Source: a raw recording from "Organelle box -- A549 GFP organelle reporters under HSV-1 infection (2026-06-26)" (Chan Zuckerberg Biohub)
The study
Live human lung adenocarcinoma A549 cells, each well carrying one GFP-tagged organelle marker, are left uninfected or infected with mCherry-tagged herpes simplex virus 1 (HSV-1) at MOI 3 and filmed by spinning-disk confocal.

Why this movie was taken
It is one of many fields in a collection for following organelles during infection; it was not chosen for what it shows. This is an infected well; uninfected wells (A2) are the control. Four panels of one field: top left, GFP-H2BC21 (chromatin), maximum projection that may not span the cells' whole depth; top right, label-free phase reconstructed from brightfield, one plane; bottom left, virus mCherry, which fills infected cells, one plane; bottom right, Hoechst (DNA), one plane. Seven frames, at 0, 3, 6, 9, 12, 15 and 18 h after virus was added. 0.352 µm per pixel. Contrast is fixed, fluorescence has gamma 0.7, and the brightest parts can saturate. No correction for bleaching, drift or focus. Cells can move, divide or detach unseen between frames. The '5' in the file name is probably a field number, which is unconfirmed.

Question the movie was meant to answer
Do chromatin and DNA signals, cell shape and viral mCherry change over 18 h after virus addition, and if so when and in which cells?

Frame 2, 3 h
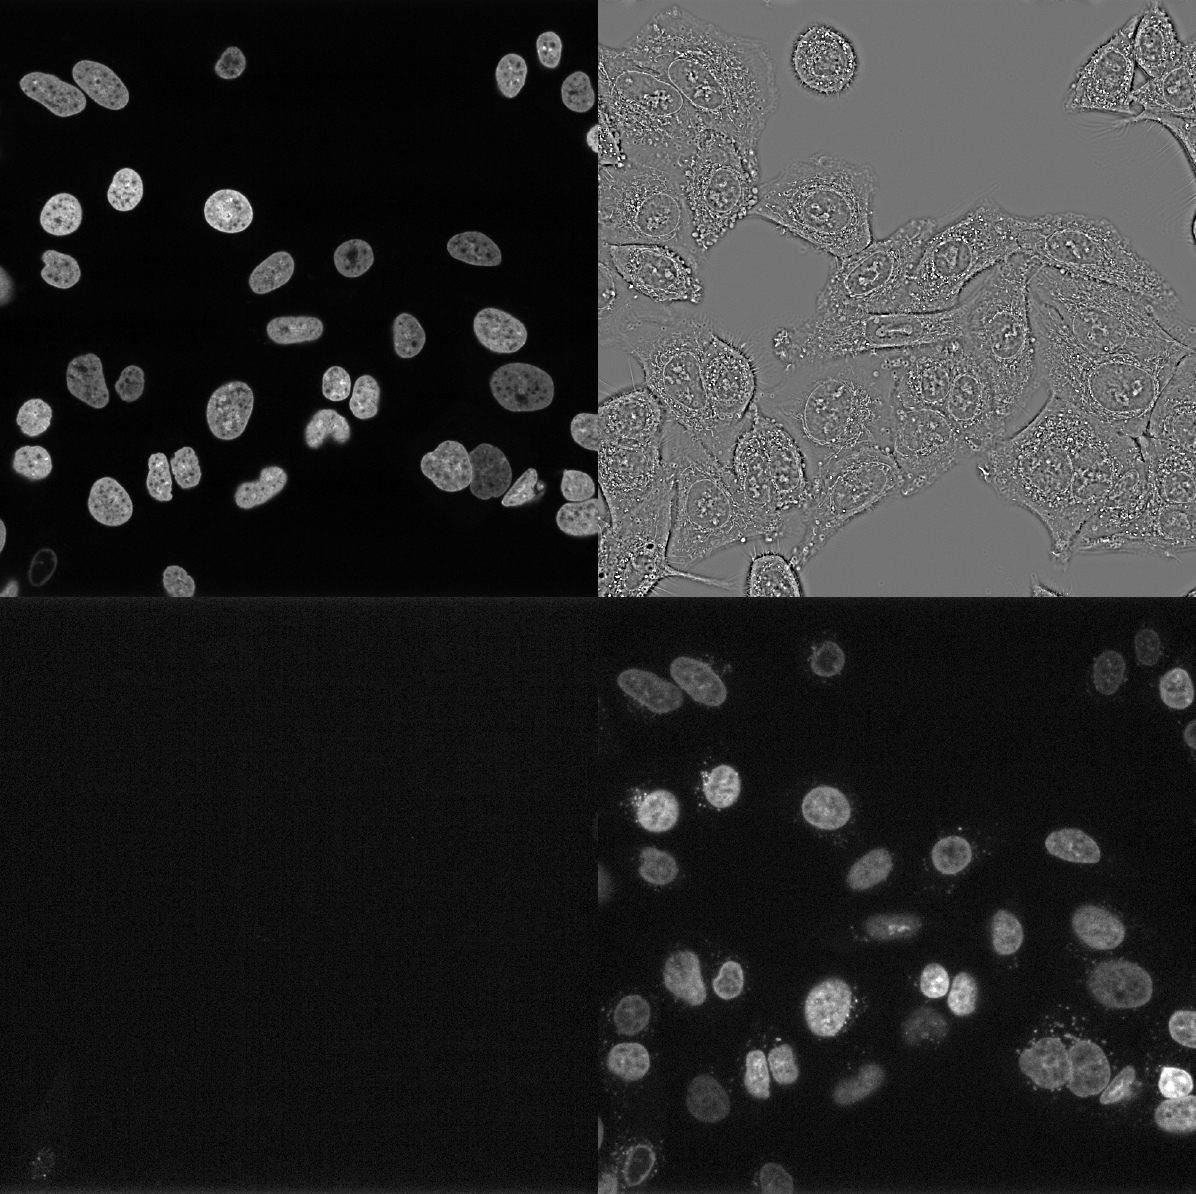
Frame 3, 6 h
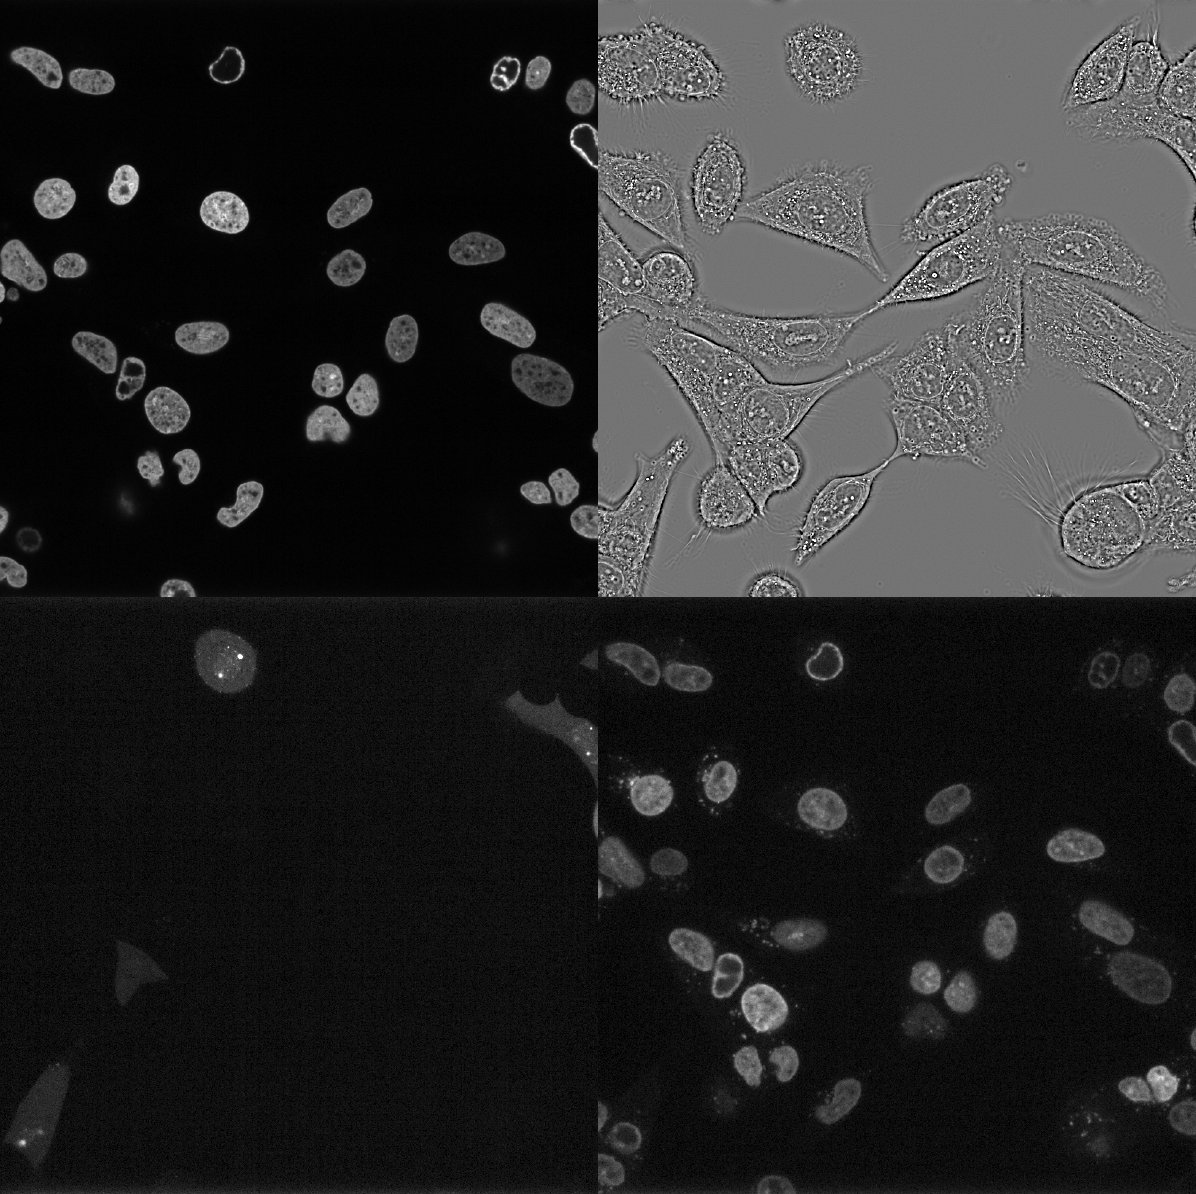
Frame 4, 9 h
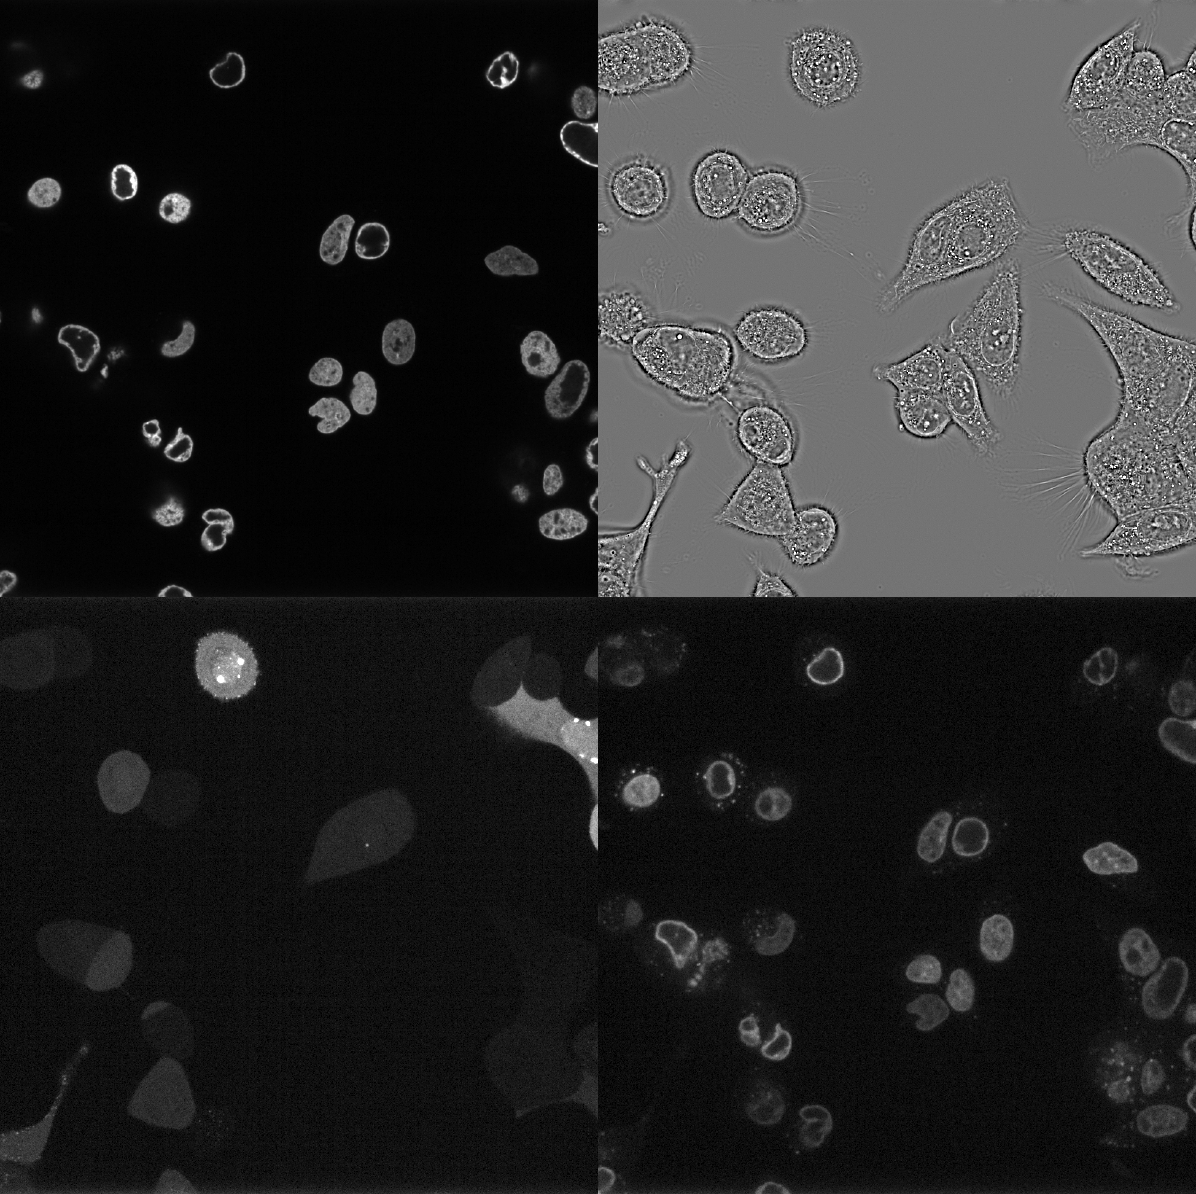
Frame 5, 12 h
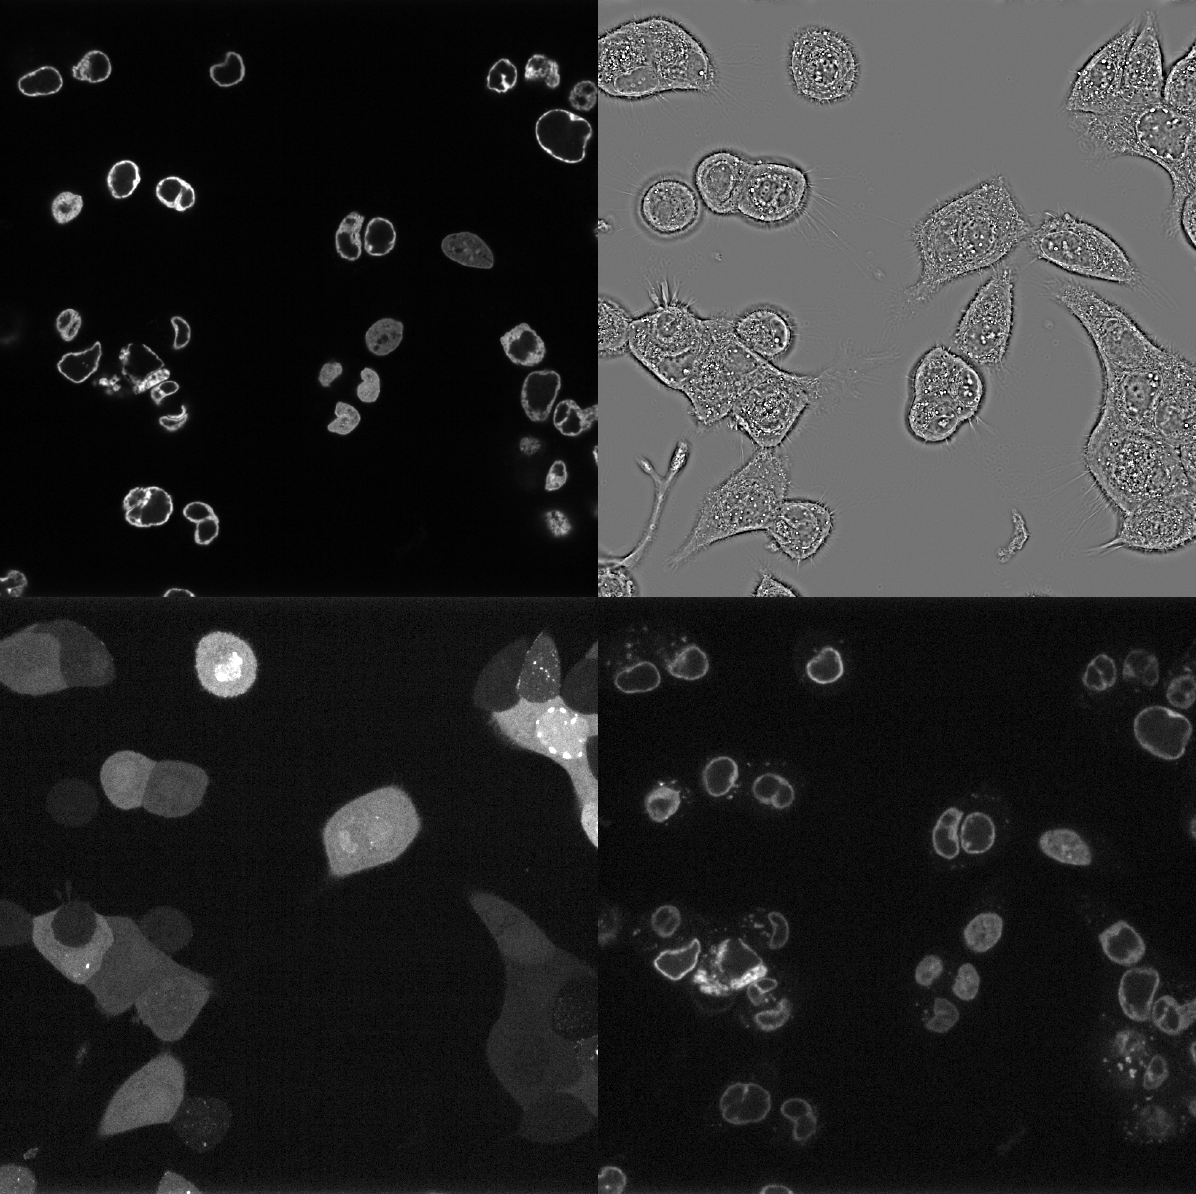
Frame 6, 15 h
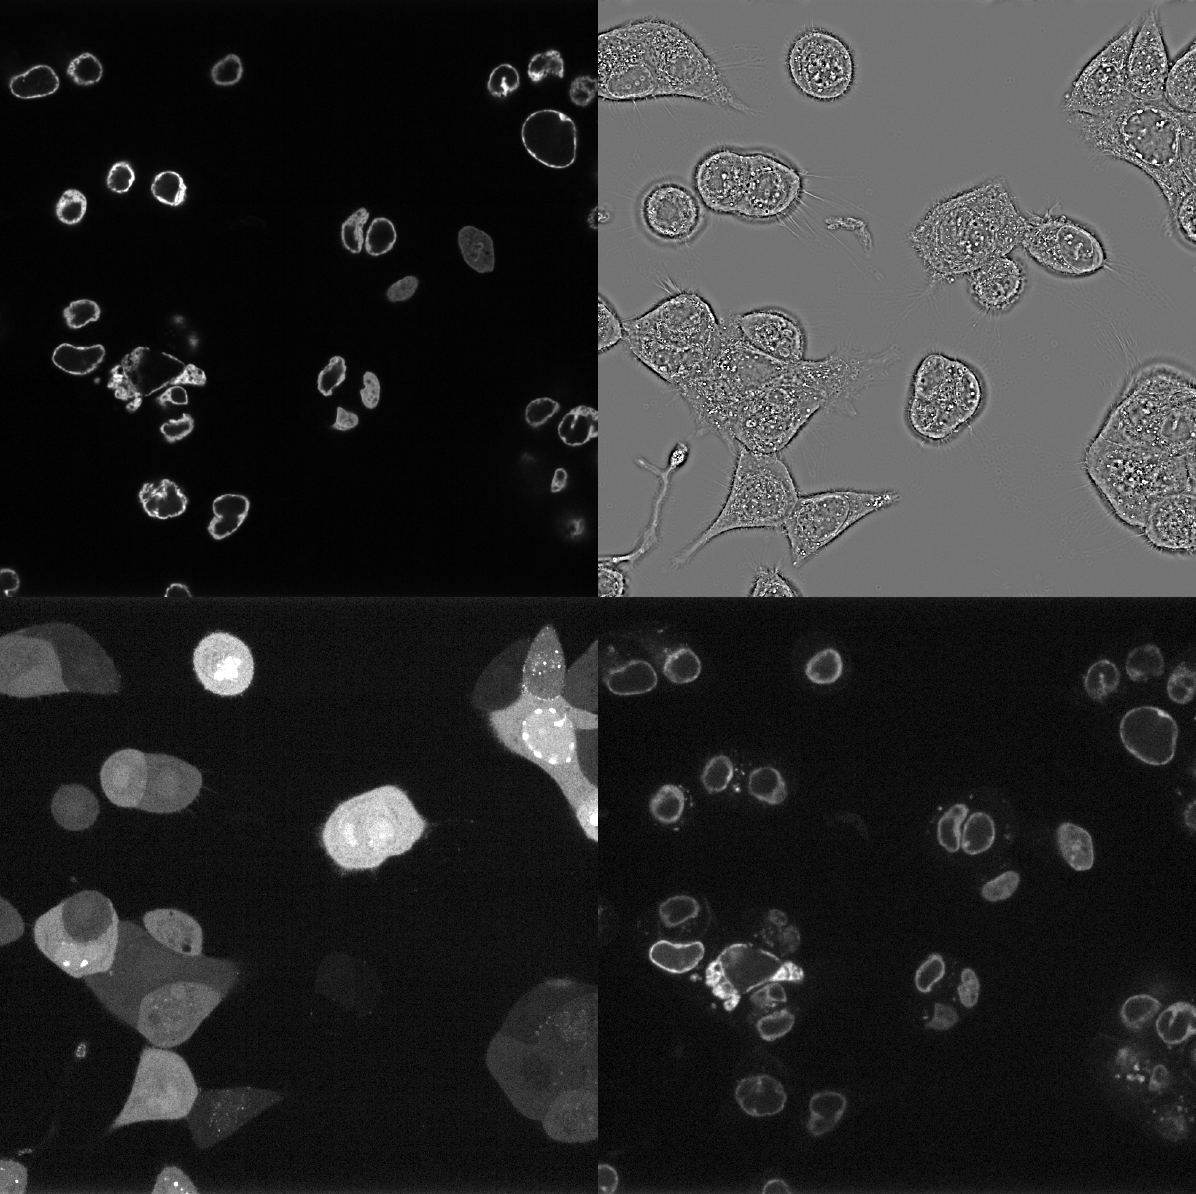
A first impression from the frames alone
Probable fusion of an infected cell with a less advanced neighbour, leaving two out-of-step nuclei in one cytoplasm. Seen: at 9 h one emptied and one filled nucleus lie in one outline with even mCherry. At 6 h nuclei at this site appear to lie in two separately outlined, mCherry-negative cells, and by 12 h both nuclei are hollowing. Known: efficient HSV-1 syncytium formation is typical of fusogenic variants, and sharp mCherry steps elsewhere in the field argue against general fusion. Inference: a local fusion delivered viral proteins or genomes to a lagging nucleus. The second nucleus hollowing after sharing a cytoplasm makes this a natural test of whether diffusible viral factors can speed a nucleus that lags.

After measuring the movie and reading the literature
Two infected cells probably merge; nuclei stay out-of-step
Between 6 and 9 hours after herpes virus was added, two neighbouring lung cancer cells probably merged into one, and the nucleus that was behind in infection cleared only partly and was still behind nine hours later.

Limits first. Fusion cannot be proved here: there is no membrane marker, no z-stack and 3 h between frames. Whether a shared cytoplasm speeds a lagging nucleus cannot be tested, because no matched unfused cell exists.

What is seen is one event in the main movie. At 6 h two neighbouring A549 cells are separate bodies with a dark phase edge between them, both without viral mCherry. At 9 h there is one body holding a round nucleus with chromatin pushed to its rim and an elongated, still filled one. Footprints are comparable (510 and 534 µm², then 949 µm²). Both nuclei match across the gap by shape and H2B-GFP (301k to 298k; 209k to 176k). Line profiles show no mCherry step. One measure disagrees: a ring round the lagging nucleus holds 0.60 of the leader's mCherry at 9 h, rising to 0.98 by 15 h. A thin edge or incomplete mixing could explain that. Two touching neighbours stay mCherry-negative to 18 h.

Local fusion is the best reading. Of seven sites enlarged in four infected movies, three were kept: this pair, one in B2_11 and one in C2_4. Three look-alikes were rejected. In one, near-equal brightness at 15 h gave way to a step at 18 h, so evenness at a single time is not enough. Uninfected wells have no cytoplasmic label and cannot serve as a full control.

The claim that fusion hurried the lagging nucleus is not supported. The leader was ahead already at 3 h (core/rim 0.65 against 1.24). The lagging nucleus cleared partly by 12 h, then stalled at 0.57-0.69 while the leader stayed near 0.1. The GFP is a maximum projection, which could hide a hollow, but single-plane Hoechst gives the same order (0.46 against 0.29 at 18 h). The lagging nucleus was still behind at 18 h in 3 of 3 pairs. It advanced in two and stayed filled in one (B2_11, Hoechst 1.33 against 0.21). So neither acceleration nor full independence is shown, and the lagging cell's own infection at MOI 3 is a sufficient cause. Filled nuclei also occur in strongly red cells not known to be fused.

No paper accompanies the record, which names no strain. The nearest opened paper, PMC5962101, says HSV-1 rarely fuses cells and counts syncytia from three nuclei. What remains new is small: lagging and leading nuclei followed inside a probable two-cell fusion.

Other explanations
1. One cell over another, membranes intact (about 0.12). Against: no mCherry step in profiles, no internal phase boundary, comparable area. For: mCherry and phase are single planes; the ring ratio is 0.60 at 9 h.
2. Binucleate from the start, seen as two lobes (about 0.05). Against: separate outlines at 6 h, nuclei about 21-29 µm apart, different H2B content and different stage already at 3 h. For: bodies touch at one end at 6 h and outlines at 0-3 h are faint.
3. Nucleus swapped by an unseen cell movement (about 0.03). Against: shape and H2B match. For: 3 h gaps.
Lagging nucleus hollowing: (a) own slower infection (favoured); (b) acceleration by shared viral products (possible, not shown); (c) intrinsically slow nucleus. In B2_11 both cells were already mCherry-positive at 6 h (10-14 v 17), so evenness there is weaker evidence for fusion, and chance equal brightness or stacking is less excluded.

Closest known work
NEAREST, opened: PMC5962101 (passages read). It states that cell fusion rarely occurs in HSV-1 infections, and studies fusion by salubrinal or syncytial mutants in Vero cells. Same: HSV-1 cell-cell fusion, including between infected partners. Differs: the assays read are fixed cells, syncytia defined as 3 or more nuclei, so two-cell fusions would not count; no comparison of nuclear stage.
Opened, passages only: PMC12499918, syncytial gK, gB, gD mutants and superinfection exclusion, no nuclear timing in those passages; PMC13556964, review, clinical isolates rarely form syncytia; PMC5676043, live single-cell HSV-1 imaging, no cell fusion in the passages returned.
Abstracts only, not opened: PMC6832731, PMC5378911, PMC8673650, chromatin marginalisation, which explains hollow nuclei.
LEFT AS NEW: following leading and lagging nuclei over time inside one small HSV-1 fusion. Not found in these searches, which cover openly licensed titles and abstracts only.

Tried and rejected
Rejected as fusions: C2_7 (270-430, 480-597), because a step persists between the two cells at 12 h; B2_11 (290-450, 280-450), because a step reappears at 18 h after near-equal mCherry at 15 h, which shows that equal brightness alone can mislead; C2_4 (120-280, 390-540), step kept. Unclear: C2_7 (320-540, 50-210).
Projection check: a maximum projection can make a hollow nucleus look filled. Single-plane Hoechst gave the same leading/lagging order in main at 5 of 5 times (6-18 h), in B2_11 at 6, 9, 12 and 18 h, and in C2_4 at 6 and 9 h. Failed by segmentation: B2_11 at 15 h in a check, C2_4 at 12-18 h in checks (judged by eye).
Went against: main ring ratio 0.60 at 9 h; C2_4 ring ratio 2.03 at 9 h and 1.25 at 12 h (the latter on failed masks). Baseline in 4 infected movies: median core/rim 1.30 without mCherry and 0.23 above 300 units, yet 35% of the 62 nucleus-frames in the latter are above 0.5, several of them these same pairs. Filled nuclei at high mCherry are thus not unique to fusion. A pre-existing binucleate in C2_7 was tried as a synchrony control but its nuclei merged in segmentation after 6 h. Hand-picked point means in B2_11 at 15-18 h partly fell outside the cell; only the top-versus-body step was kept. 0 h core/rim is unreliable because of blur.

